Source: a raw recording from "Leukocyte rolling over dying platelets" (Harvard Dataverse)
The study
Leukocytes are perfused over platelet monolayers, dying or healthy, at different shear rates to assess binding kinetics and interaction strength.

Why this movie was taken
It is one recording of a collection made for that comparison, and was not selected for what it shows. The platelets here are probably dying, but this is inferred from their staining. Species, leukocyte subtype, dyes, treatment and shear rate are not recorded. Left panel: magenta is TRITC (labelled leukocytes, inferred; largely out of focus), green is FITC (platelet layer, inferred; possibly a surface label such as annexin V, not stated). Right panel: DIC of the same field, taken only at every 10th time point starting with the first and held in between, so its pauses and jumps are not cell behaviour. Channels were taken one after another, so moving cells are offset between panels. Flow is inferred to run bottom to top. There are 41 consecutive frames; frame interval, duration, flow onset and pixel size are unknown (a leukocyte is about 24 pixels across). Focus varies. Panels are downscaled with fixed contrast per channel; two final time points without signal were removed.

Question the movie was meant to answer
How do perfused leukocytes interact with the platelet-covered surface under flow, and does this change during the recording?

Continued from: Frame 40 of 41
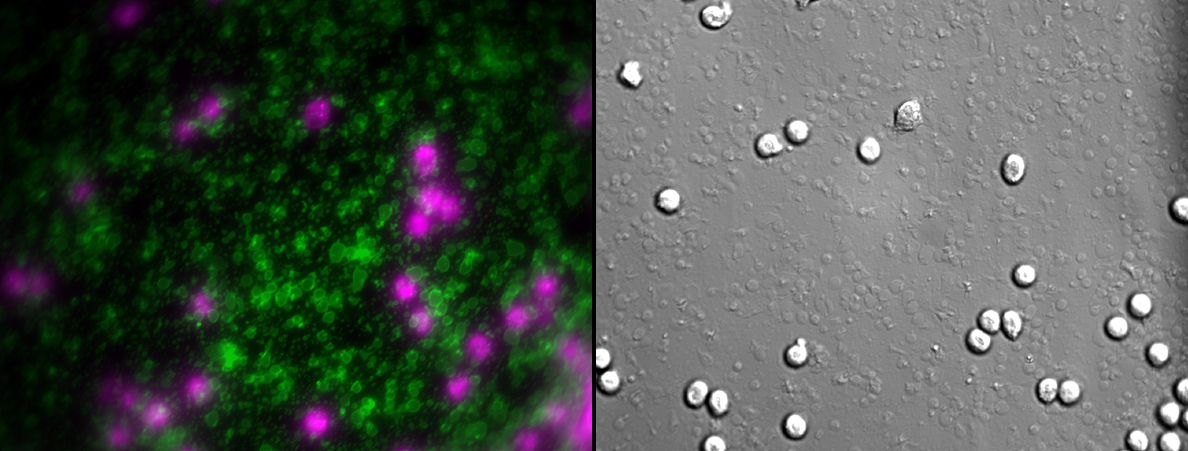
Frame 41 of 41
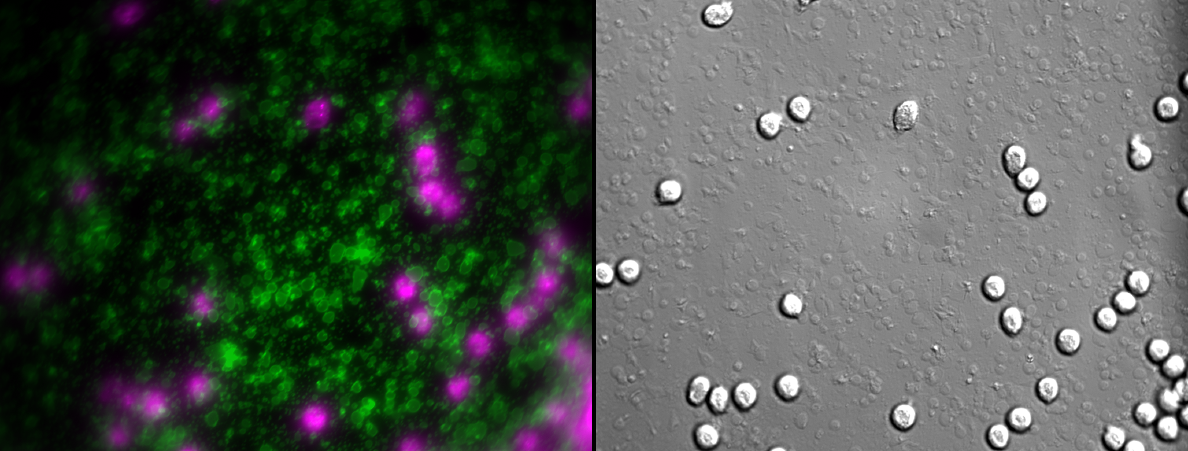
The leukocytes end as they began, split between lasting adhesion and brief capture, but more now occupy the platelet layer. The crowd comes apart: one member runs about four diameters or more downstream, while another moves up behind the bright roller, which is the oval cell in DIC. The runner is probably the second newcomer, which had covered about four diameters in the frame before, so the crowd may never have held it. The leukocyte held upstream of the bright roller hardly moves and the first newcomer now advances only slowly, so crowding did not secure every cell. The runner is missing from the new DIC image, presumably taken later, and has probably left the field.

DIC shows about 38 leukocytes, against 29 at frame 31. A close pair upstream has barely shifted over those ten frames, while newcomers enter nearby, so continued delivery plus slow release probably explains the buildup. The granular cell keeps its site but looks narrower and has lost its side projection, suggesting reshaping while attached.

The platelets show no visible loss, so bond failure appears to release leukocytes without stripping the layer. Without a healthy control or known shear, this movie cannot attribute the mixed binding to platelet death.

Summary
Perfused leukocytes bind an uneven carpet of platelets, many rounded or ring-like as expected of dying, ballooned cells. From other work, platelet P-selectin engages leukocyte PSGL-1 through short-lived bonds that allow rolling, and this contact can itself activate β2 integrins within about one to two minutes, sooner when GPIbα is engaged (PMC9692129). No receptor is labelled here, so those roles are inferred.

In frames 1–7, most leukocytes travel downstream, from under half to about five diameters per frame, while a granular cell and a drawn-out cell hold. Fast cells thin out by frame 11. Steps just after each DIC image are about two to three times longer than their neighbours in most cells, probably because that interval is longer. Apart from this, many established cells slow in frames 12–16 and again in 22–26: the bright roller goes from about a third of a diameter per frame to almost nothing. New cells keep arriving, and DIC counts rise from about 15 at frame 11 to 22, 29 and 38 at frames 21, 31 and 41. Late newcomers pause beside slower cells, then often release (frames 31–41), but one brakes at frame 33 and stays. The granular cell holds its site throughout, and the platelet layer shows no visible loss.

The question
The movie answers this partly. Leukocytes interact in a graded way: brief tethering with release, slow creeping, and arrest. Frames 4–7 show the mixed speeds, frames 31–33 and 37–41 show pausing and release, frames 32–41 show one fast cell becoming nearly arrested, and the granular cell shows arrest in every frame.

The interaction does change: more cells occupy the layer from frame 11 to 41, and many resident cells slow. Continued delivery plus slow release probably explains the buildup. Passing cells still cover about four to five diameters per frame at frames 23 and 40–41, much like the fast cells at the start, so a large drop in shear is unlikely and stronger bonding of the residents is the better guess. Without shear rate and frame interval this is not proven, and bond kinetics and strength cannot be calculated. Without healthy platelets for comparison, nothing here can be attributed to platelet death.

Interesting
First, a few leukocytes carry a strong FITC haze downstream (two in frames 4–7, a weaker one to frame 11), whereas the bright roller has more TRITC but only a trace of FITC. Simple bleed-through is therefore unlikely. They may carry platelet fragments or vesicles, or, if the stain is annexin V, be dying leukocytes that bind it themselves. I am confident that the signal travels with the cells, less so of its source, and autofluorescence remains possible. Single-stain controls, a platelet-specific marker such as CD41 and a leukocyte viability dye would test this.

Second, leukocytes accumulate in pairs and short strings, including two rows of three at frame 41. Adherent cells may capture or shelter newcomers, or share a sticky platelet patch. The grouping is clear, but its cause is uncertain, and the earlier trio broke up by frame 33. Blocking leukocyte PSGL-1 or L-selectin, with tracking against platelet density, would help.

Third, the granular cell narrows between frames 1 and 41 without leaving its site, its outline shrinking by about a fifth as a side projection is lost. It may be a different subset or an activated, reshaping cell. I am confident of the change in outline, not its meaning. Subset and viability markers with Mac-1 blockade would distinguish these.

